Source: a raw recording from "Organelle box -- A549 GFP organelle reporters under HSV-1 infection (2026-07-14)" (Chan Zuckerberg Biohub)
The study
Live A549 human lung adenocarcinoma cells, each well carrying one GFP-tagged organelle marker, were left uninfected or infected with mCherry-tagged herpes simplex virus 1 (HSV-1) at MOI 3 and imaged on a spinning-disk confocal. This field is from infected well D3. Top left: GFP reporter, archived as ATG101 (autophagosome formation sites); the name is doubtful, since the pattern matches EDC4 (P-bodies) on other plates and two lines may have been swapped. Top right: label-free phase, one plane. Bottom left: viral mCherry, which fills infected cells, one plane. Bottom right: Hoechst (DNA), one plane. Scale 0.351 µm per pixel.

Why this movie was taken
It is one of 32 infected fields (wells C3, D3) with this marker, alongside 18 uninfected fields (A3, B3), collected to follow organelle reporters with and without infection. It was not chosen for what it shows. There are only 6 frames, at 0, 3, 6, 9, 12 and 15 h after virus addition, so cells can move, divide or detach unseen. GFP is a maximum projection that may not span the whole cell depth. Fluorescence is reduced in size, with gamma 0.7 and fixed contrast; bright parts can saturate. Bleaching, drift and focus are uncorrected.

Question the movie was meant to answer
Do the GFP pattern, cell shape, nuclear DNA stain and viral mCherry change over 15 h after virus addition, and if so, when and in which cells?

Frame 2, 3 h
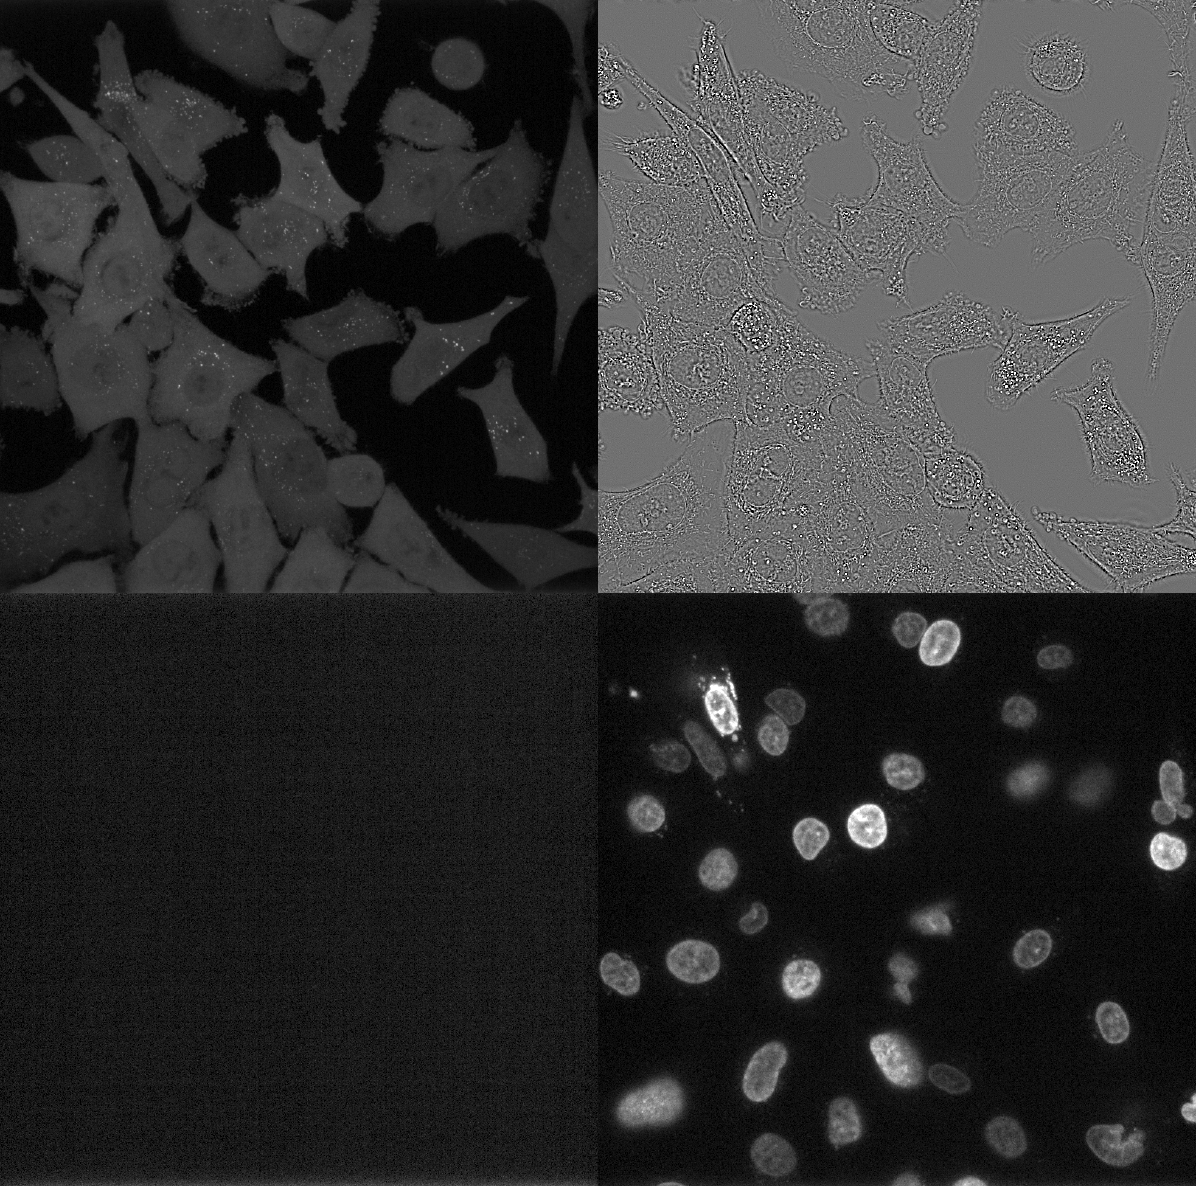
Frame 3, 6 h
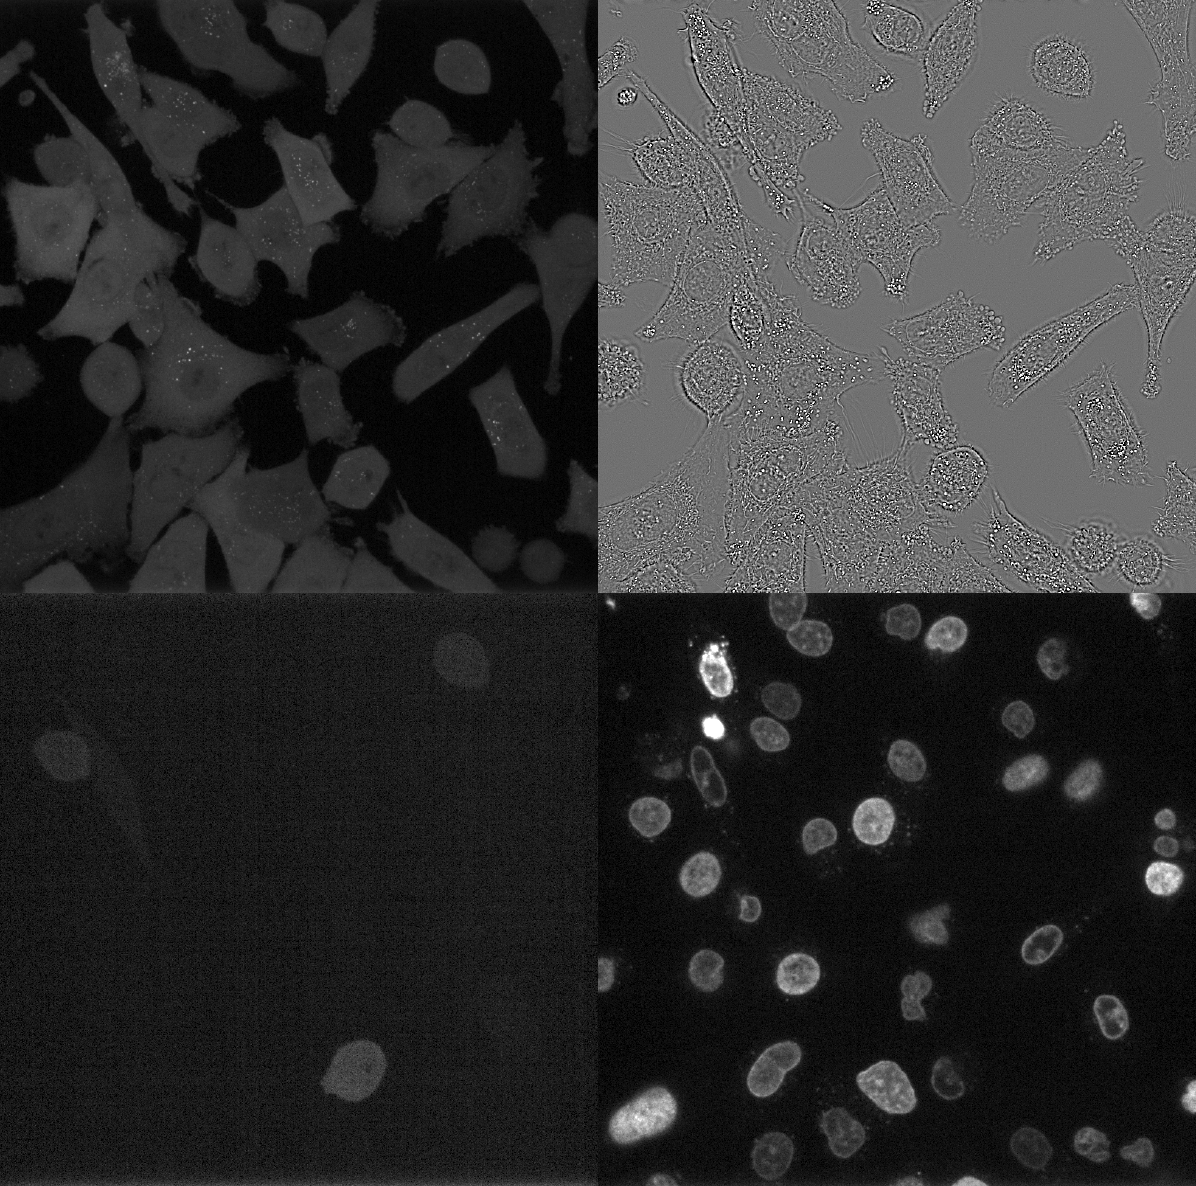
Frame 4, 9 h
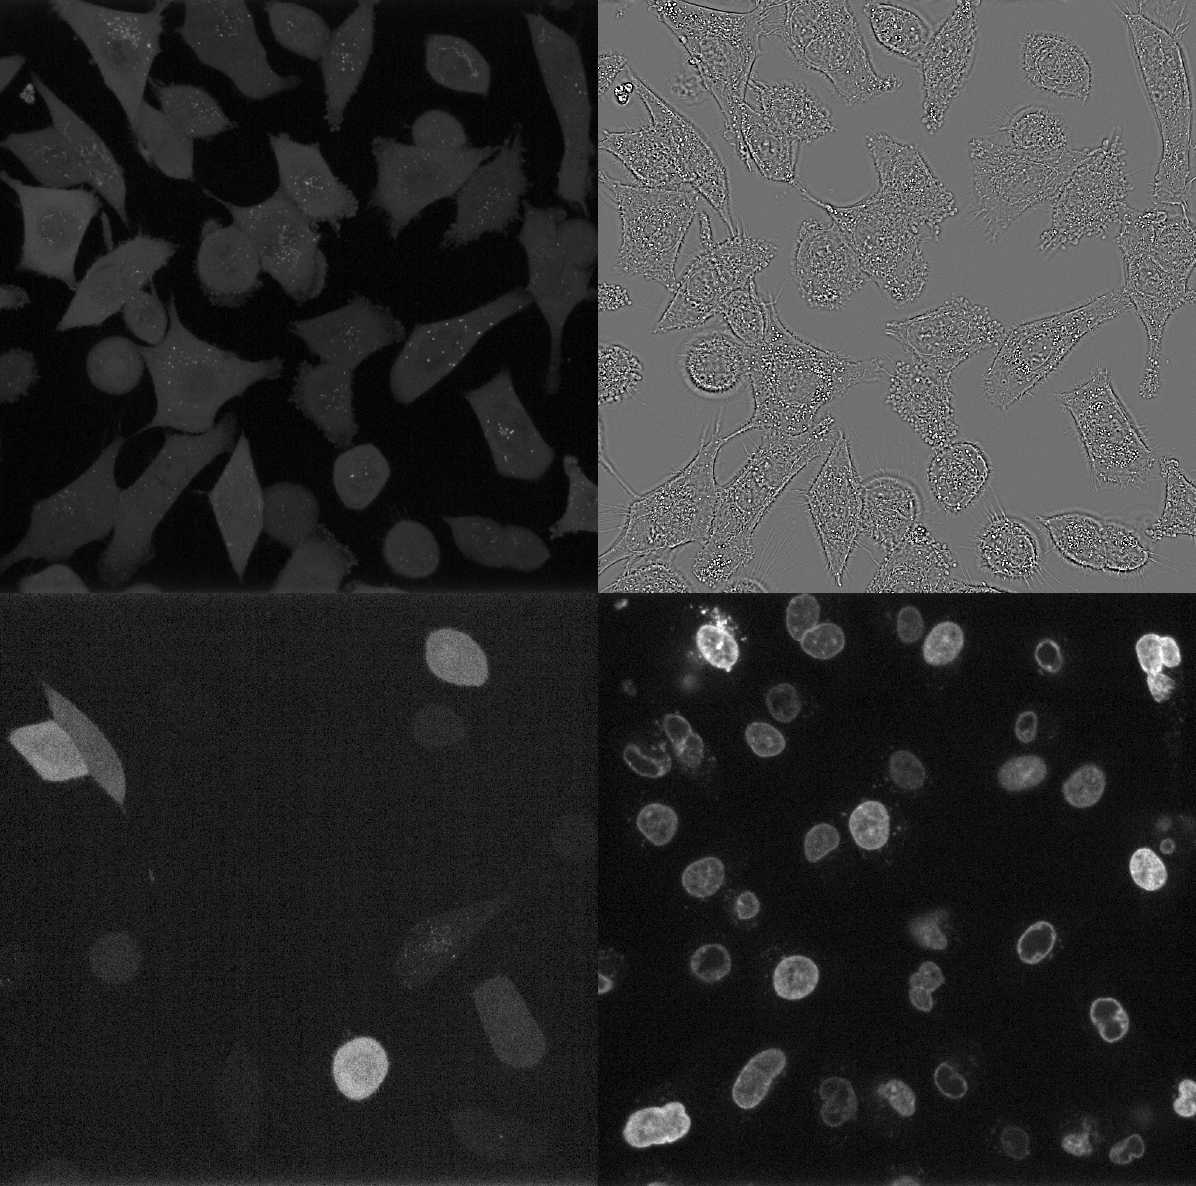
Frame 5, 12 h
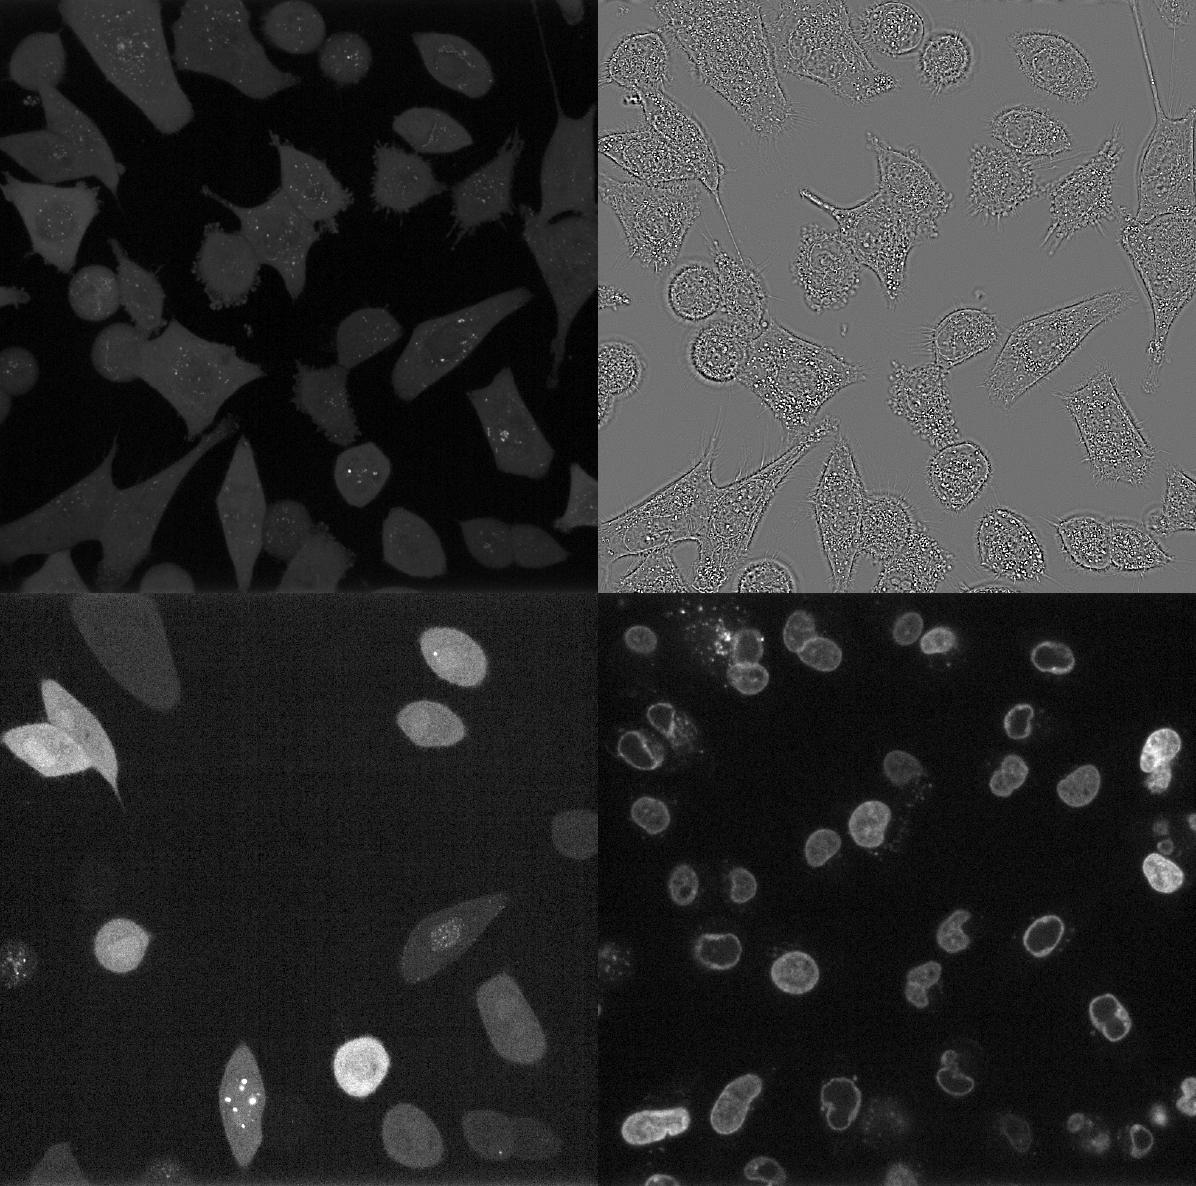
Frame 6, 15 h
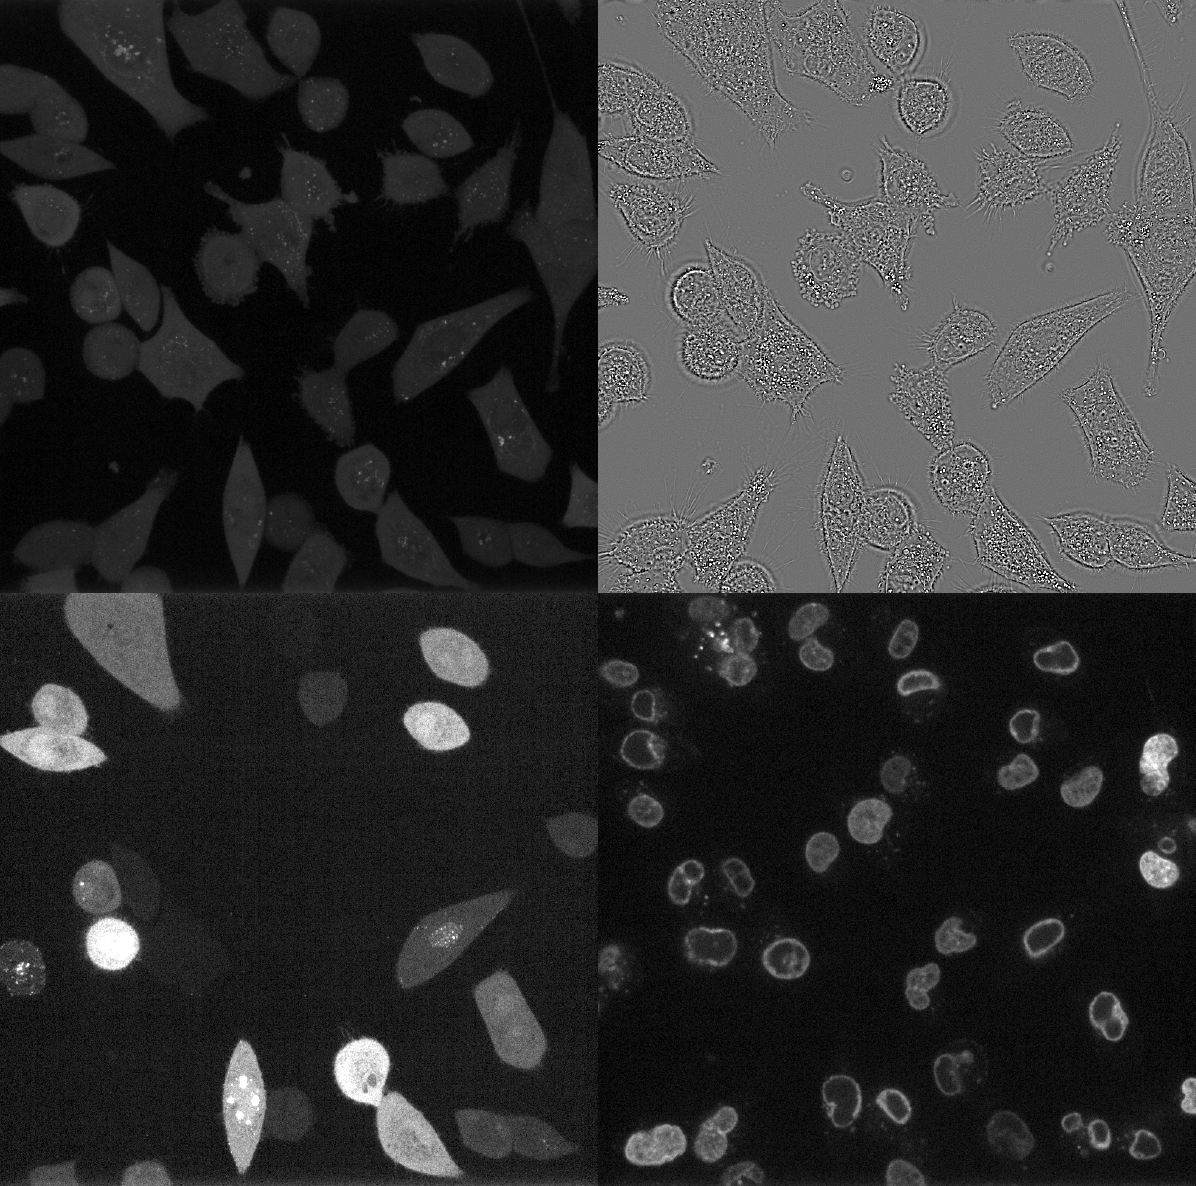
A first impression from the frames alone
Reporter-negative cells also retract and lose diffuse GFP. Frames and earlier measurements: cover falls from about 69% to 43% and diffuse GFP by about 45%, in positive and negative cells alike, while uninfected fields fill in and hold GFP within about 15%. About two in five cells are still negative at 15 h, most with filled nuclei. Inference: candidates are tegument-driven host shutoff without productive expression, abortive infection, paracrine signals from infected neighbours, or an inoculum effect. A response without visible viral expression is not explained by the background.

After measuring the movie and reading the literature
Cells lacking viral signal still shrink and dim
In wells given herpes simplex virus, cells that show no red viral signal at 15 hours have lost as much of their green host reporter as red cells and most have also drawn in, while no tracked cell in uninfected wells did both; why is untested.

What cannot be tested here comes first: whether negative cells contain virus, whether vhs acts in them, and whether the inoculum alone would do the same. The uninfected wells may not have been mock-treated, and treatment is confounded with well.

What is seen is clear. Across three infected fields in two wells, 22 of 23 cells that are mCherry-negative at 15 h have lost GFP to 0.72 of start or less, as have 47 of 49 positive cells, against 7 of 70 uninfected cells. Retraction accompanies the loss in 18 of 23 negatives and 33 of 49 positives, and in 0 of 70 uninfected cells. Negatives and positives differ in GFP by -0.018 (95% CI -0.05 to 0.021). Individual negatives visibly draw in, with filled nuclei and background-level mCherry.

Some measurements narrow the reader's account. At 3 h infected and uninfected GFP fall equally (p=0.54), so the specific loss starts between 3 and 6 h. Control medians at 15 h are 0.86, 1.27 and 0.94, wider than 'within 15%'. Five of 23 negatives do not show both changes. Negatives are not a fixed class: cells turn red in every interval, including 3 of 7 between 15 and 18 h in C3.

Onset of red does not correlate with GFP loss at 6 h, but earlier expressers shrink earlier in two of three fields. GFP loss therefore looks like a response to exposure, retraction at least partly like progress of infection. None of 23 negatives has marginated DNA at 15 h.

Projection and thresholds do not explain this. Cells rounding up should not dim in a maximum projection, nuclear-region and ring GFP agree, and footprint loss survives a threshold scaled to the dimming. Bleaching differences between wells were not measured directly.

The favoured explanation is host shutoff by incoming tegument plus infection below the reporter's detection. The nearest paper opened, PMC6070287, shows vhs-dependent shutoff in HSV-1 cells with little or no ICP4; PMC6570482 shows 45% ICP4-negative cells at MOI 2, most cells carrying viral transcripts. 'Not explained by the background' is thus too strong for the GFP half. Retraction is less expected, since the published shutoff-zone cells look morphologically normal. What remains new is following the same reporter-negative cells live through lasting loss and retraction.

An inoculum effect is the main rival. Local signalling has no support: cells nearer red ones kept more GFP or showed no trend. In D3_14, however, 6 of 20 cells were already red at 6 h, so timing does not exclude it there. Verdict: a repeatable observation, a new case of a known kind, cause untested.

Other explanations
1. Inoculum, medium or well effect, about 22%. For: GFP loss is near-uniform and unrelated to reporter onset; treatment is confounded with well; the record does not say whether controls were mock-treated. Against: earlier expressers retract earlier in two of three fields, which ties part of the retraction to infection but says nothing about the GFP loss. Not excluded.
2. Paracrine signal from red neighbours, about 8%. Against: in main and C3_3 only 3/30 and 2/22 tracked cells are red at 6 h when GFP has already fallen; but in D3_14 6/20 are, so timing is no argument there. Distance to the nearest red cell at 9 h: rho -0.45 (p=0.035), -0.06, -0.62 (p=0.054); cells nearer to red ones kept more GFP, opposite to a local signal. A well-wide signal is not excluded.
3. All negatives are simply slow, about 7% as the whole answer; otherwise part of the best explanation. For: conversions in every interval. Against as whole answer: 38%, 17% (15 h) and 20% (18 h) of cells remain negative, and none of the tracked 15 h negatives has marginated DNA; longer imaging is needed.
4. Bleaching, focus, projection or threshold artefact, about 3%. Uninfected fields lose as much by 3 h, then hold or regain; nuclear-region and ring GFP agree; the footprint result survives a threshold that follows dimming. Infected and control exposure is assumed equal from the record.
5. mCherry missed in one plane: cannot account for the loss itself, only for the label negative; dim positives are detected in that plane.

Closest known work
PMC6070287 (opened, passages): nearest. Plaque edges; HSV-1 cells with undetectable or very low ICP4 have translation shut off, vhs-dependent. Same: single-cell shutoff without clear viral protein. Differs: 30-min synthesis pulses rather than the same live cells followed; shutoff transient; shutoff-zone cells look morphologically normal. Left as new here: the same reporter-negative cells followed live to 15 h, losing a host protein as much as positives, and mostly retracting.
PMC6570482 (opened, passages): ICP4-YFP HSV-1, MOI 2, 45% negative, most cells with viral transcripts. Same: large negative fraction. Differs: no host-reporter loss or shape change in the passages read.
PMC7925104 (opened, passages): rapid vhs mRNA loss in bulk RNA; no single cells or shape.
PMC10374626 (opened, passages): infection alters uninfected neighbours (p-ERK, cell state) and P-bodies in HeLa. Same: change in marker-negative cells. Differs: fixed cells; retraction not seen in the passages read.
PMC10317221 (opened, passages): rounding uncoupled from virus production through vhs-VP22.
PMC7097924, PMC9327678, PMC11083458: abstract openings only.

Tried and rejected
GFP loss from 3 h (frame 2): rejected, same as uninfected at 3 h. Phase-texture cover: unhelpful. Distance test for a paracrine signal: no support, trend opposite. Puncta per cell fall in infected and some uninfected fields, so not specific. Hoechst falls in controls too. Fixed-threshold footprint could shrink from dimming alone; replaced by an adaptive threshold, result held. Only cells tracked through every frame count: 30 of 45, 22 of 37, 20 of 34 nuclei in infected fields. Multinucleate and touching cells split footprints imperfectly; links were not all checked by eye.

